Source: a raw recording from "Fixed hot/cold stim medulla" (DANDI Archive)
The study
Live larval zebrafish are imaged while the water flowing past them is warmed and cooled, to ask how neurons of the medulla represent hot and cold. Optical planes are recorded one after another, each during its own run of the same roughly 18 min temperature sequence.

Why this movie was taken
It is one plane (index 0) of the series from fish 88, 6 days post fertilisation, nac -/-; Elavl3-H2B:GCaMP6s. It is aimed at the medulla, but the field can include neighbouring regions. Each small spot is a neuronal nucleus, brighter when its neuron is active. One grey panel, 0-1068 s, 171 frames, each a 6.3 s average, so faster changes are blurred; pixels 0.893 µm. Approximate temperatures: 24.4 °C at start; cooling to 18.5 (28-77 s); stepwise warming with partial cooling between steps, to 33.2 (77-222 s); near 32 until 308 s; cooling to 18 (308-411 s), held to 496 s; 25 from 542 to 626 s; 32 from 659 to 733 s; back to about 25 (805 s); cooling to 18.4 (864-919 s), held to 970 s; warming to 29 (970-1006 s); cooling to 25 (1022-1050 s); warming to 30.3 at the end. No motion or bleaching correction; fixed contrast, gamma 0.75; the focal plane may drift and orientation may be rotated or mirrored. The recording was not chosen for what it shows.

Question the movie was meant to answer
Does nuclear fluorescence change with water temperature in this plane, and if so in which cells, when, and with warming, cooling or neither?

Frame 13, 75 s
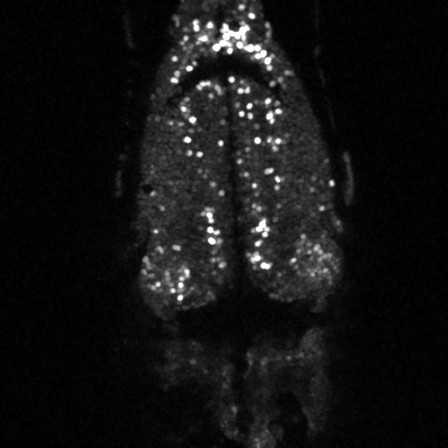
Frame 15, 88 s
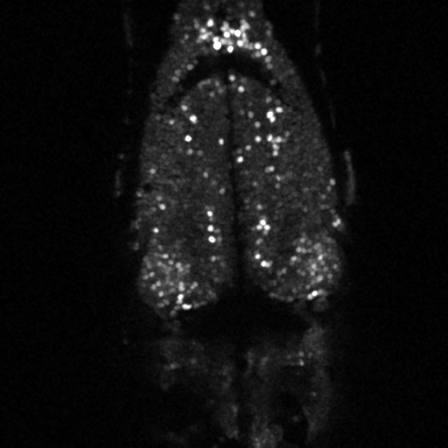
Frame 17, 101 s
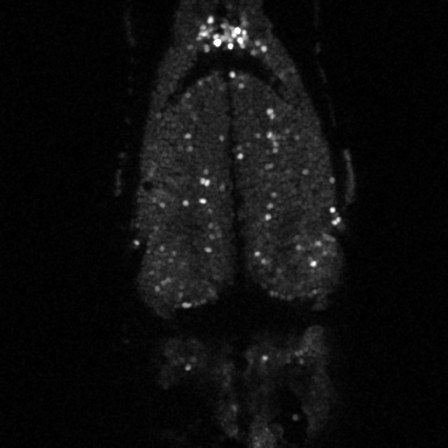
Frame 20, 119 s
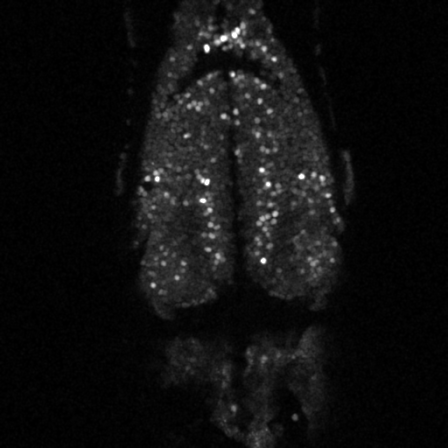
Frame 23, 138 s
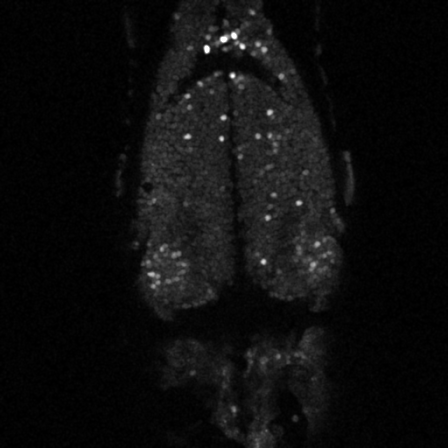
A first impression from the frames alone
A neuron bright in both cold and heat but dim near 25 °C (U-shaped temperature response). Seen: this nucleus is strong at 57-75 s (cold), faint at 101 s, very bright at 226-302 s (heat), moderate at 364 s, bright again at 390-427 s (cold), faint at 515-521 s, weak at 578-609 s (25 °C), very bright at 666-729 s (heat), weak again at 854 s, bright at 911-942 s (cold) and faint at 986 s. It fades partly late in the long cold hold (465-484 s). The notes sort cells into cold-preferring and heat-preferring, and mention only one chain neuron that stays lit. A requirement for more signal in cold than in heat would miss this class. Inference: it could report distance from a preferred temperature, thermal aversiveness, or convergence of hot and cold pathways. It stays bright between bursts (239, 333-339 s), so chain bursts alone do not explain it. It is weak at 1005 s in warm water, but the focal plane had shifted then.

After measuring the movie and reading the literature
One spot brightened in cold and in heat
One spot the size of a nerve-cell nucleus in a baby zebrafish's hindbrain brightened in all three coolings to about 18 °C and, less clearly, in both holds near 32 °C, but it did not dim at every pass through 25 °C, and two cells lying one above the other cannot be ruled out.

The deciding tests cannot be run: neighbouring depth planes and a repeat of this plane are not available, so one neuron cannot be told for certain from a hot and a cold neuron stacked in depth. Two further results weaken the claim. Between heat and cold the target moved 0.73 px more in y than the mean of seven neighbours (sd 0.30), and only 12 of 21 heat frames are brighter than every frame near 25 °C.

What is seen is one spot at (257,136). It was 3.60, 3.19 and 3.34 times its low baseline in three coolings to about 18 °C, and 2.50 and 2.19 in two holds near 32 °C, against 1.15 and 1.24 in the two long 25 °C holds. Relative to those two holds, 20 of 21 heat frames and 19 of 19 cold frames are brighter. Earlier and passing 25 °C periods were brighter (1.64-1.87), so the heat response is best supported by the second hold, which is bracketed by dim periods.

The time course is not a plain U. The lowest signal comes on rewarming at 22-24 °C, and the second cold response falls from 3.19 to 1.35 while the water stays cold. Distance from 25 °C explains 18% of variance; cold and heat terms alone 19% (not significant), and 46% with rates added. Final steps to 29-30 °C evoked nothing, when the field had moved and heat cells were generally weak.

The opposite doublet is two nuclei, one mainly cold-active and one following neither pattern, so it does not repeat the finding.

Could processing create the shape? Averaging over 6.3 s can turn bursts into a seemingly sustained signal. Clipping near the nucleus in 15 of 19 cold frames flattens cold peaks but cannot create a response; it could bias the centroid. Focus drift alone is unlikely (sharpness correlation 0.22). Population activity correlates 0.61, and its removal leaves the shape but a small second cold response. The clip covers almost the whole run, so excerpting is not a concern.

Selection matters. In 22% of stimulus shifts some cell among 586 was as two-ended as this one; the count of 18 cells, however, exceeded all 156 shifts (maximum 13). None of five other movies exceeded its control, and counts were not consistently above independent mixing.

The record reports no such cells. The nearest work opened describes broadly tuned fly neurons; heat-and-cold spinal neurons are known in rat and mouse. What is left as new is one candidate nucleus, not a class, a cause or a function.

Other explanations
1. Two overlapping nuclei, mostly stacked in depth, one hot and one cold (about 0.30). For: centroid correlates with temperature (r -0.82 to -0.93); displacement from heat to cold was (1.02, 1.84) px against a neighbour mean of (0.96, 1.11), an excess of 0.73 px in y; other close pairs exist in this plane (doublet; heat and cold cells about 1.6-1.8 px apart at 189,106). Against: x agrees within 0.06 px, the neighbour at (269,136) moved 1.49 px in y, and a single earlier comparison left about 0.3 px; clipping in cold could distort the centroid.

2. Arousal or population bursts (about 0.15 as main cause). Correlation with mean population activity 0.61; population mean alone explains 26%. The shape largely survives regression. Behaviour was not recorded. Cells such as (209,226) and (209,211) are cold cells with brief heat bursts.

3. Slow decline plus noise on a cold cell (about 0.07): ~25 °C values fall from 1.87 early to about 1.2 later, so the first heat hold is less secure; the second, bracketed by 1.15 and 1.24, is not explained this way.

4. Focus drift of one nucleus (about 0.03): sharpness proxy correlates 0.22; steady drift gives one peak. It may explain the final warm failure.

Coding models: linear T 1% of variance; |dT/dt| 0%; |T-25| 18% (no shift reached it); separate cold and heat terms 19% (shift p 0.27, not significant); with warming and cooling rates added 46% (no shift reached it). Distance from 25 °C is thus a real but poor description.

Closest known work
Nearest opened: PMC10624821 (passages), Drosophila. 'Broadly tuned' TPN-III thermosensory neurons respond to both heating and cooling onset. Same: one cell, both directions. Differs: ON transients largely independent of absolute temperature; here heat is sustained and |dT/dt| explains 0%. It also says such cells exist in mammals.

PMC8687733 (passages): rat wide-dynamic-range dorsal horn neurons answer noxious heat and cold (thresholds 43 and 20 °C), with a two-ended response curve, and cites 86% of such neurons responding to both. Differs: spinal, noxious, electrophysiology.

PMC5214752 (passages): some mouse spinoparabrachial neurons respond to both cold and heat.

PMC4923899 (abstract opening only): human TRPA1 with U-shaped thermosensitivity; a lead only.

Left as new: at most one candidate nucleus of this kind in a larval zebrafish hindbrain. Zebrafish heat-circuit papers are recalled but were not retrieved.

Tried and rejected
Factorisation split the target into hot and cold footprints about 1 px apart. I first put this wholly down to tissue motion using one neighbour; seven neighbours leave 0.73 px in y unexplained, so overlap stays open. The same tools do find the true doublet.

Mean-based U counts (26 in main; null maximum 20) were replaced by medians because of burst cells.

A dedicated U class is not supported: observed against expected if heat and cold labels mixed independently were 18/11.0 (main), 22/45, 20/23, 18/20, 13/11, 24/19.

An early statement that heat frames exceed 25 °C frames in 20/21 used only two of six ~25 °C periods; with all six it is 12/21.

One paper id tried was unrelated.

